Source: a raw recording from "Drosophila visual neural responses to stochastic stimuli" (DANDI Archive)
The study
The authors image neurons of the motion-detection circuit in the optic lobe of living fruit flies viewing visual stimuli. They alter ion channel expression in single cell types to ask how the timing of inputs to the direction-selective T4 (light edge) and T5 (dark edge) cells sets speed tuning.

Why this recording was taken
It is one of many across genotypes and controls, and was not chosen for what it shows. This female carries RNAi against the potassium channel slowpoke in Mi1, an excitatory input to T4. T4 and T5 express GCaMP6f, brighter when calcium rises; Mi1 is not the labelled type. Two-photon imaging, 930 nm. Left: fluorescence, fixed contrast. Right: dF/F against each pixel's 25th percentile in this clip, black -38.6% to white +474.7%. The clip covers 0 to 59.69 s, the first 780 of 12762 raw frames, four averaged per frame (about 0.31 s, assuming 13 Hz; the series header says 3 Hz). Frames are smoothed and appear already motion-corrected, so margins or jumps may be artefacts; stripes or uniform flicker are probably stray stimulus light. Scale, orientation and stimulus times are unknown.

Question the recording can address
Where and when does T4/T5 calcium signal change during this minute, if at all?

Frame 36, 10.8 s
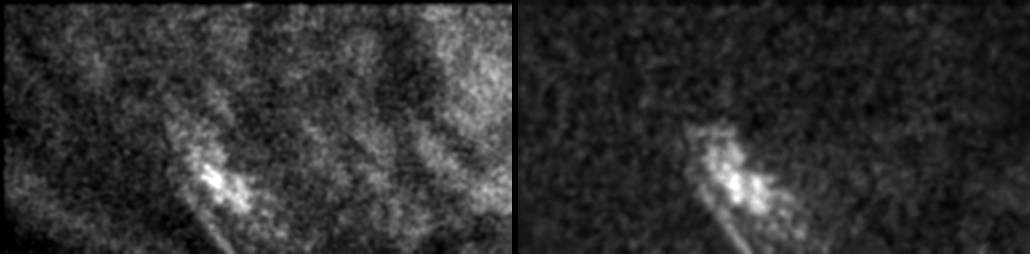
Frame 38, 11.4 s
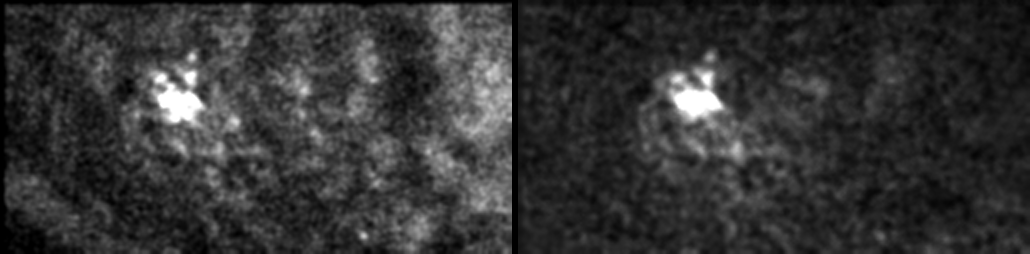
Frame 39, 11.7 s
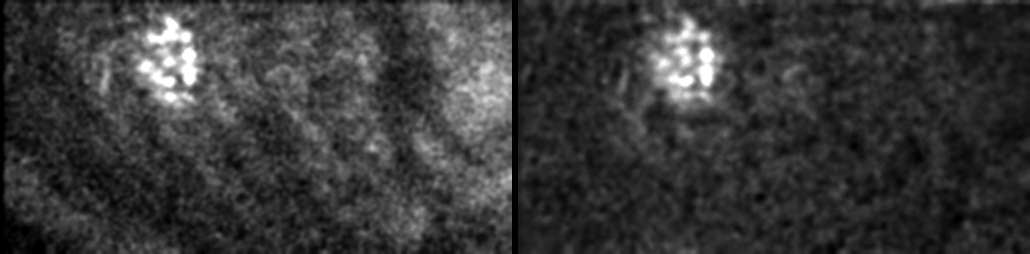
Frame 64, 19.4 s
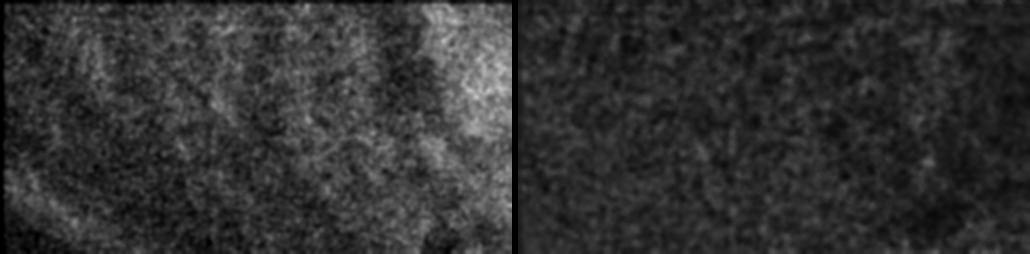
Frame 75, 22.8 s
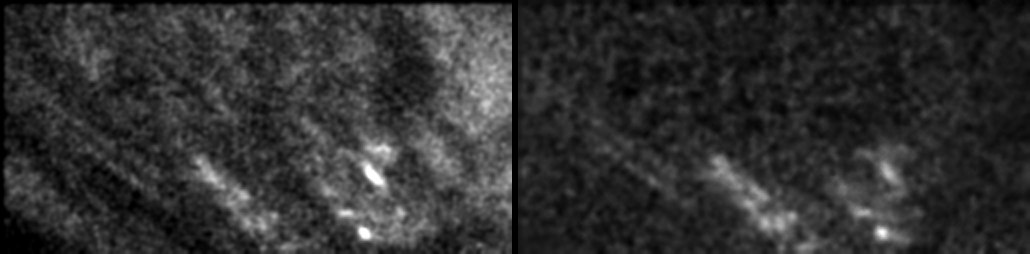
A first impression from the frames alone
Four bands may show a mirror-symmetric direction order: forward, reverse, reverse, forward. The frames show four responding groups, roughly evenly spaced across the field. From the strand side inward, band A fires in sweeps 1, 2 and 5. Band B fires in sweeps 3 and 4. Band C is the compact cluster of sweep 4 at 46.2-46.5 s. Band D is the second group of sweep 2 at 22.8-23.7 s. A and D therefore go with one direction, B and C with the other. From established knowledge, the lobula plate has four T4/T5 layers, in order front-to-back, back-to-front, up and down. A diagonal edge, or broad tuning, could drive layers 1 and 4 together and then 2 and 3 together, giving this order. The notes describe only two adjacent opposite bands. The four-layer reading is inference, and C and D partly overlap by eye.

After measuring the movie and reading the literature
Four motion-sensing bands light up in opposite pairs
In a fly's motion centre, activity sweeping one way lights the two outer of four neighbouring strips of nerve endings and activity sweeping the other way lights the two inner ones, in 3 of 6 flies examined, which fits the already known four direction layers driven by a tilted or broadly matched moving edge.

What cannot be tested comes first: the clip holds two directions on one axis, without stimulus file or layer marker. The core of the four-layer reading, that bands A and B prefer an axis at right angles to C and D, is therefore not shown.

What is seen: T4 and T5 terminals occupy four lobula plate layers, one per preferred direction. Here four bands lie side by side, and after straightening their peaks fall near 0, +22, +52 and +82 pixels. A forward-against-reverse index runs +0.7 in A, about -0.5 through B and C, and +0.55 in D. Activity runs up the image in sweeps 1, 2 and 5 and down in 3 and 4. Frame shifts are at most 0.6 pixel. Averaging four raw frames cannot make opposite bands, mean projection gives the same order, and quiet windows are empty. Each sweep is one trial, apart from sweep 5 repeating sweep 1.

The order appears in 3 of 6 movies. The clearest is a Mi4 driver control in another orientation: outer bands peak at 132-141% and 52-66% in the first two sweeps; in the reverse sweeps the inner-low band reaches 128% and 166%, the inner-up band 19% and 175%. The second RNAi fly has the same signs with blurred borders. Two movies barely respond in the sweep windows, and one is active but not separable. It is not specific to slowpoke knockdown.

Several measurements go against a tidy scheme. D answers strongly in only one of three forward sweeps and C in one of two reverse sweeps. C also responds in forward sweep 2 and shares pixels with D towards the bottom. B and C have the same sign and merge in two of the three flies.

The best explanation, about 75%, is that the bands are the four layers and an oblique edge or broad tuning drives layers 1 and 4 together, then 2 and 3. Two split layers, or D lying in another neuropil, remain possible.

This is known biology. PMC5047565 mapped four layers and showed diagonal motion activating mainly the two related ones. PMC8769539 showed with ON and OFF edges that layer A and B cells mostly prefer diagonals. The source paper could not be opened; its abstract does not mention layers.

One loose end is weak C in sweep 3 but strong C in sweep 4 in 2 of 3 flies; the third contradicts it. Alternating edge contrast could be the cause, and the strands of this movie do pair sweeps 2 and 4 (correlation 0.71), but the stimulus order is unknown.

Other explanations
1. Bands are split or branching parts of only two opposite layers: about 12%. For: B and C merge without a sign change in main and rec_15983115. Against: separate parallel bands in the control.
2. Band D lies in lobula, medulla or other neuropil: about 10%. For: no marker, adjoining dense tissue, C and D share pixels at the bottom. Against: neuropil holding all subtypes mixed should answer both directions, whereas D is strongly directional in main.
3. Registration, focus or display artefact: under 2%.
4. Effect of Mi1 slowpoke RNAi: under 2%, given the Mi4 driver control.
5. Why C and D differ between sweeps of one direction (separate question): contrast polarity (T4 against T5), edge angle, or variability. In the strands of the main movie sweeps 2 and 4 correlate 0.71 and 1 and 3 0.37, which favours alternating contrast. The odd/even pairing in rec_15983111 (0.69, 0.76) has horizontal borders like stray light or shift margins, so I do not count it.

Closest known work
PMC5047565 (opened), nearest: GCaMP5 in T4/T5 terminals, four lobula plate layers mapped, 45-degree diagonal gratings activate mainly the two vector-related cardinal regions. Same: two of four layers recruited by one direction. Differs: gratings of known direction; no travelling front in the parts read.
PMC8769539 (opened in passages): GCaMP6f, ON and OFF edges in eight directions; layers A-D front-to-back, back-to-front, up, down; layers A and B tuned mostly to diagonals and varying with depth; four or two subtypes seen per plane. Differs: single-cell maps, many directions.
PMC10522332 (opened in passages): light/dark edge classing only.
PMC6361130 (abstract only): one layer per subtype.
Maisak et al. 2013, the original four-layer map, is cited by these papers but was not found or read.
Left as new: nothing established beyond these.

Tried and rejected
Motion or registration. Maximum projection as the source: mean projection gives the same order, and quiet windows are empty. Margin peaks in dF/F are edge artefacts and were excluded. C and D as wholly the same processes: no at the top, partial overlap below. RNAi-specific: rejected by the control. Speed along the bands as a clue to edge angle: too coarsely sampled. Odd/even pairing in rec_15983111: likely confounded by horizontal margins or stray light.

